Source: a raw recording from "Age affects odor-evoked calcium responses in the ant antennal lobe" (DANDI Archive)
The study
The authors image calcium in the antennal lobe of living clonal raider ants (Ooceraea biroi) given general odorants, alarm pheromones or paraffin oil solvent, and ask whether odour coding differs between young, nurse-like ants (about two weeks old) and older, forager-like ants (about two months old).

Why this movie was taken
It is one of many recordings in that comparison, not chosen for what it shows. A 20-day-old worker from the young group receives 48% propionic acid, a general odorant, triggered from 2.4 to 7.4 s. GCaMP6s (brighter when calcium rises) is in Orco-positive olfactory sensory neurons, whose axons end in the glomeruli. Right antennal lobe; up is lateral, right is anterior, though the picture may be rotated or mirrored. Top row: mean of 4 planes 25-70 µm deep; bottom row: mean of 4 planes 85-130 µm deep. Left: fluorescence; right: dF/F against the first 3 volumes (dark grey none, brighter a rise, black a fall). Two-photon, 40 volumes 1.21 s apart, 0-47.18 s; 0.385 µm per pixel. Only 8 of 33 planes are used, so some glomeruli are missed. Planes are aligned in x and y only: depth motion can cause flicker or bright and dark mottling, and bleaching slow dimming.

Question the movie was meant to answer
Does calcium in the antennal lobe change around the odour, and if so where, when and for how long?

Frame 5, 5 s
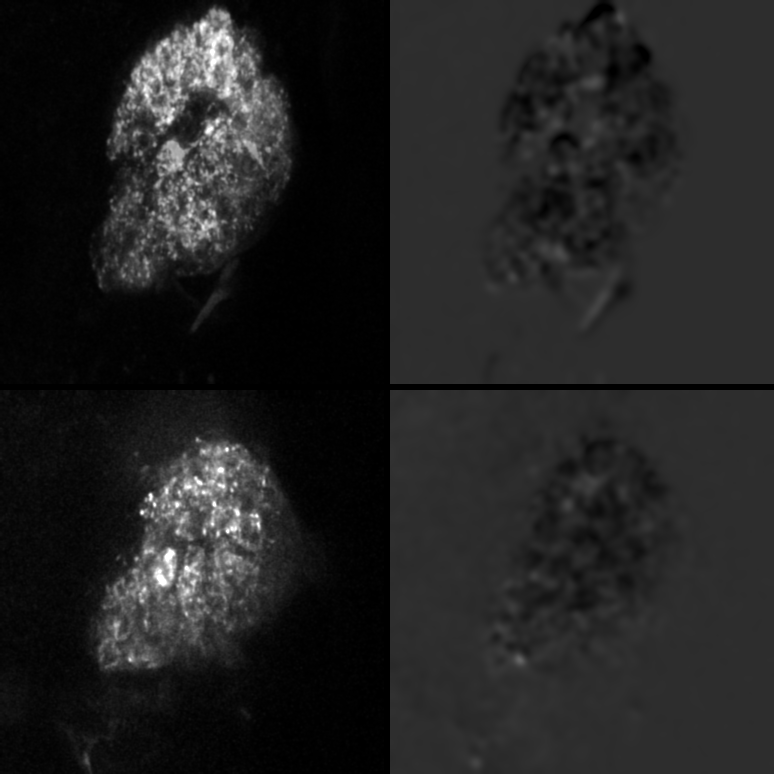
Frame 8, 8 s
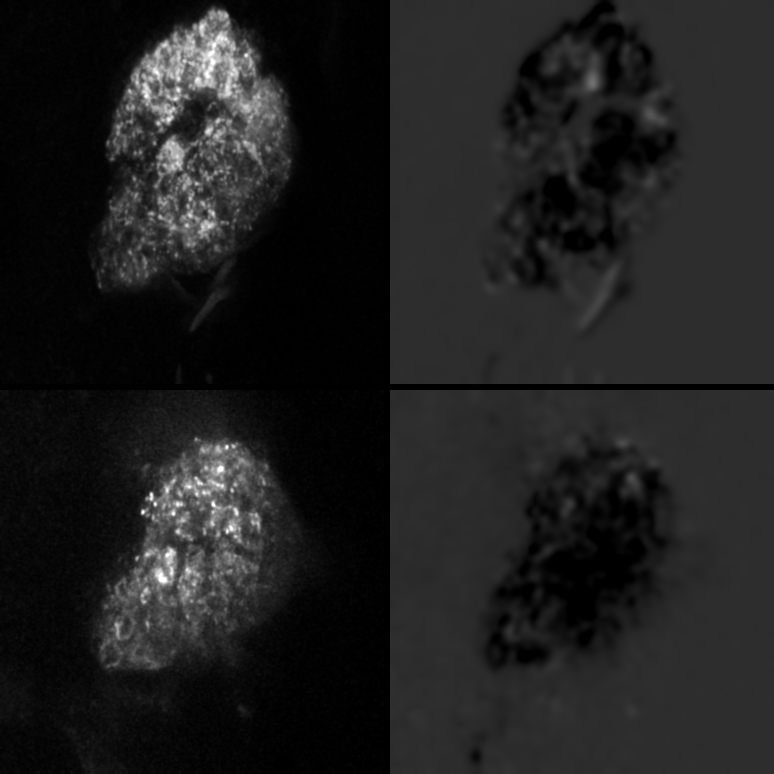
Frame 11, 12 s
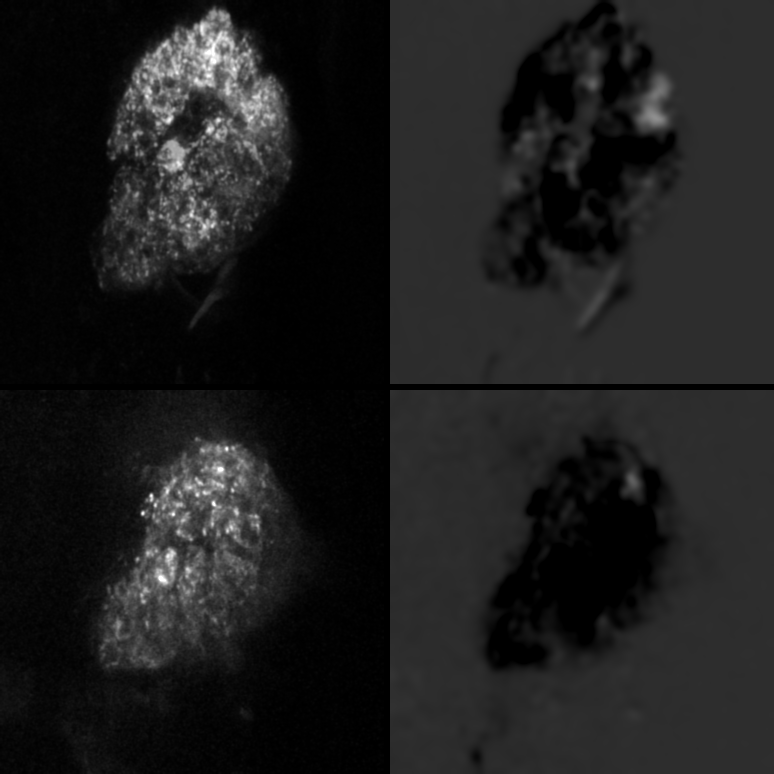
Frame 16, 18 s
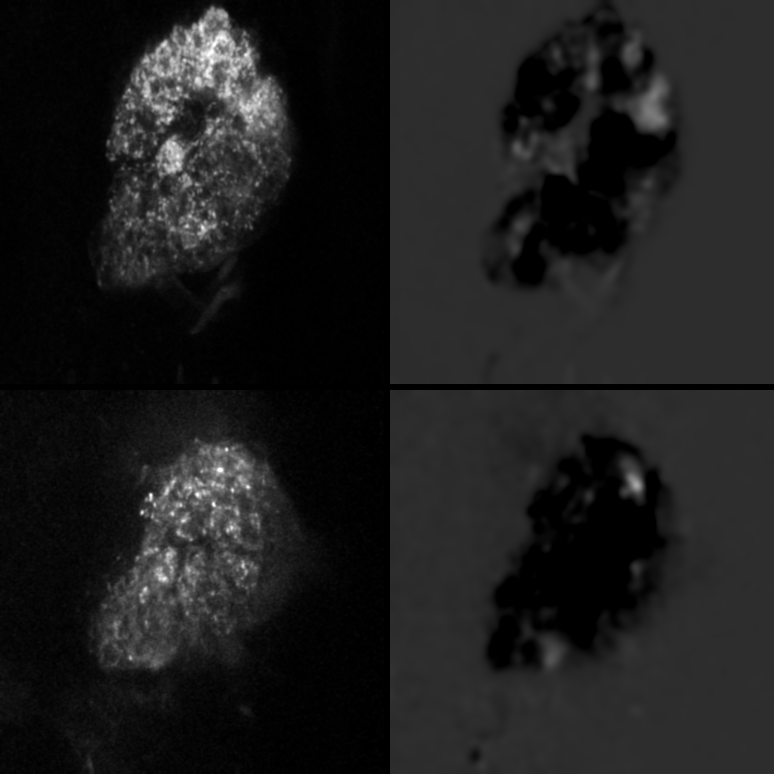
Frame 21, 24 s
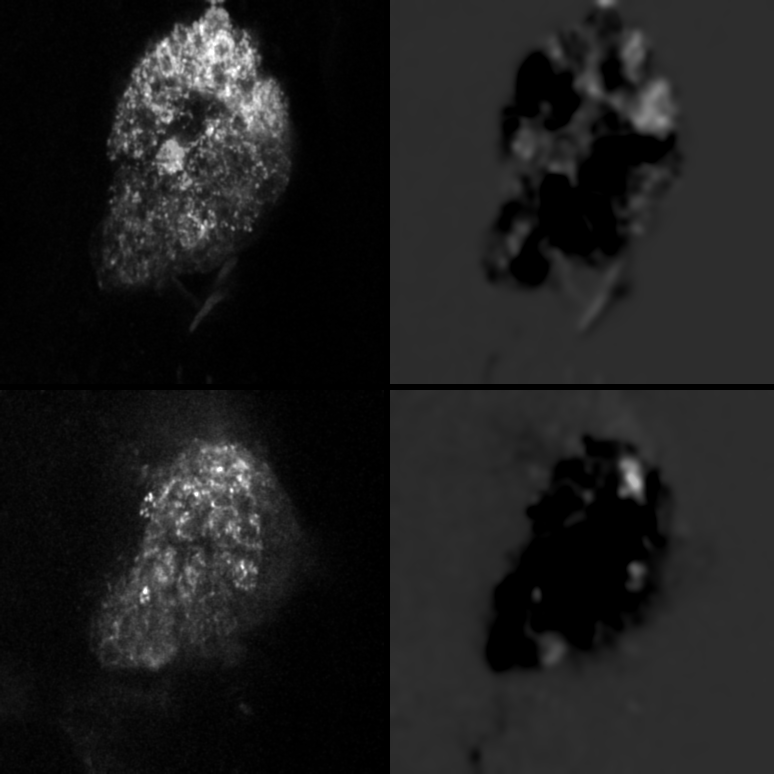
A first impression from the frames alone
Propionic acid is followed by a lasting, lobe-wide loss of GCaMP6s signal. Seen: dF/F darkens from about 5 s, during the odour pulse. By the earlier measurements it reaches about 28% below baseline deep and 19% shallow by 12 s, and it is flat by about 15 s. Deep outlines stay recognisable while they dim during the onset. Established: some odours reduce resting odorant-receptor activity in Drosophila, and local interneurons can inhibit sensory terminals presynaptically. Inference: an odour that most Orco inputs report by losing signal would code by suppression, not by sparse excitation. The earlier notes report similar falls in other propionic acid trials, which makes chance drift less likely. Bleaching, repeatable movement and indicator acidification are not excluded.

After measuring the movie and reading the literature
Propionic acid dims most ant smell-nerve endings
In four of four propionic acid trials opened (three young ants), the calcium-sensor signal over most of the imaged antennal lobe fell by about 15-27% within 12 s, but with no solvent trial to compare, and a smaller fall in one pheromone trial, this is not yet shown to be silencing by the acid.

Two limits come first. No solvent trial was available, and two tests did not come out cleanly: an onset break was clear in only 4 of 8 acid traces, and the deep planes of a pheromone movie also dimmed 15% where texture was stable.

Most odours in this data set are judged by which glomeruli brighten. After 48% propionic acid, the GCaMP6s signal of Orco-positive terminals instead fell by 18% (shallow) and 27% (deep) by 12 s, then levelled off. Deep planes were still 34% down at 47 s; shallow planes had returned to -6%. At frames 9-13, 98% of deep lobe pixels were below baseline. The observation is confirmed; 'lasting' is strictly true only deep.

It occurred in 4 of 4 acid trials, in three young ants, with falls of 15-27%. Isopropanol in the same ant raised the signal strongly. A pheromone trial in a fourth ant fell 8-9% by 12 s and, in its shallow planes, slid to -24% by the end. Some of the acid fall is therefore probably generic.

Movement is the main rival. Texture drifts in every movie, and averaging four widely spaced planes can turn depth movement into dimming. Where texture still matched baseline, tissue dimmed 15-25% in 8 of 8 acid traces, but the pheromone deep planes overlap that range. The deep pattern repeated between two trials of one ant (r=0.63), which a repeatable twitch could also give. In antC, by eye, glomerulus-sized patches darken beside ring-shaped glomeruli that do not, yet a structure at the frame edge, perhaps the other lobe, dims with the same step.

Suppression of resting calcium is my leading account, at about even odds. What is seen is dimming. That it is calcium is inferred. Receptor inhibition, presynaptic inhibition, sensor acidification and airflow are untested, and so is any claim about coding.

The nearest paper is the source: 'a very small negative deflection' to propionic acid in two glomeruli of young ants. Its maximum projection and threshold for rises could hide a broad fall, but its supplements could not be opened. Odour-evoked inhibition of sensory neurons is established in Drosophila, acetic acid evoked antennal chloride signals there, and calcium falls occur in ant projection neurons. What is left as new is the breadth and size, not found in ten searches: a new case of a known kind. The next step is to compare existing paraffin oil and 3% acid trials after depth registration of all 33 planes.

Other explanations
1. Movement in depth or slight defocus, about 20% as main cause; certainly contributes late. For: texture match falls in every movie; the pheromone deep planes lose 15% in stable tiles; a repeatable odour-driven twitch could reproduce maps. Against: stable tiles dim in 8 of 8 acid traces; antB's movement at frame 4 cut shallow texture match to 0.64 with mean signal +1%. The cross-depth test saw no shift, but planes are 15 um apart, so it is weak.
2. Generic within-trial decline or bleaching, about 12% as main cause, probably 5-9 points of every fall. For: pheromone -9/-8% at 12 s and shallow -24% at 47 s; isopropanol slips about 4-5% before its rise and ends at -11% shallow; the acid repeat falls from the first frame. Against: plateau and shallow recovery in the acid movies; similar starting shallow brightness in the three ant2 movies (1657, 1619, 1486). Deep starting values differ more (576, 373, 400).
3. Acid lowering sensor brightness, about 10%. Propionic acid enters cells and this sensor class dims at low pH (established knowledge). Against: vapour reaches the antenna, the imaged axons are in the brain, and the fall starts within seconds. Not tested.
4. Tail of an earlier strong odour response, about 5%. For: isopropanol decays over 40 s and the acid repeat slopes before odour. Against: flat pre-odour signal in antB; plateaus.
5. Laser or optical loss, about 3%. Far background -8 to +3% shallow and -10 to -3% deep, against lobe falls of about 15-27%; weak, because that background is dim and mixed.
6. Airflow or valve switching: not separable without solvent trials; isopropanol in the same ant shows no equal fall but its excitation would hide one.

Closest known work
Nearest: PMC11265976 (Hart 2024, passages opened). Same ants, odour and data; very small negative deflections in two glomeruli of young ants. Left as new: a fall over most of the imaged lobe, 15-27% by 12 s, in 4 of 4 trials.
- PMC5676773 (Cao 2017, passages opened): odours inhibit Drosophila sensory neurons by reducing constitutive receptor activity, confirmed with GCaMP in glomeruli. Same sign and cell type; selected receptor types, not a lobe-wide fall or propionic acid.
- PMC6957311 (passages opened): acetic acid raised chloride at the fly antennal tip, without significant calcium response, in Orco-labelled neurons. A related acid; no calcium fall shown in the passages read.
- PMC2841603 (passages opened): calcium decreases in 12% of responses in Camponotus. Projection neurons, other odorants, local.
- PMC6660600 (passages opened): mosquito receptor inhibition by other odorants.
- PMC13733831 (abstract only): spontaneous sensory-neuron calcium in O. biroi pupae, not adults.
PMC10334690, tried from memory as the authors' earlier study, was not in the collection.

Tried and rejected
- Structures outside the lobe in ant2 as a laser or movement control: they fluctuate several-fold by themselves.
- Far background as a laser control and cross-depth correlation as a shift test: both weak.
- Acid against isopropanol maps: r -0.35 shallow, -0.18 deep, but baselines registered poorly (0.60, 0.32), so not used.
- The antC edge structure as a control: it dims too, which counts against me unless it is the other lobe.
- Isopropanol as a solvent substitute: it excites strongly.
Could the excerpt have produced the fall? Saturation no (under 0.3%). The dF/F panel turns black at -25% and hides the unevenness, so it was not used for numbers. Averaging 4 planes 15 um apart, with alignment in x and y only, can turn depth movement into apparent dimming; this could produce part of the fall and was not ruled out. The 3-frame baseline is short, so pre-odour slopes are poorly known.

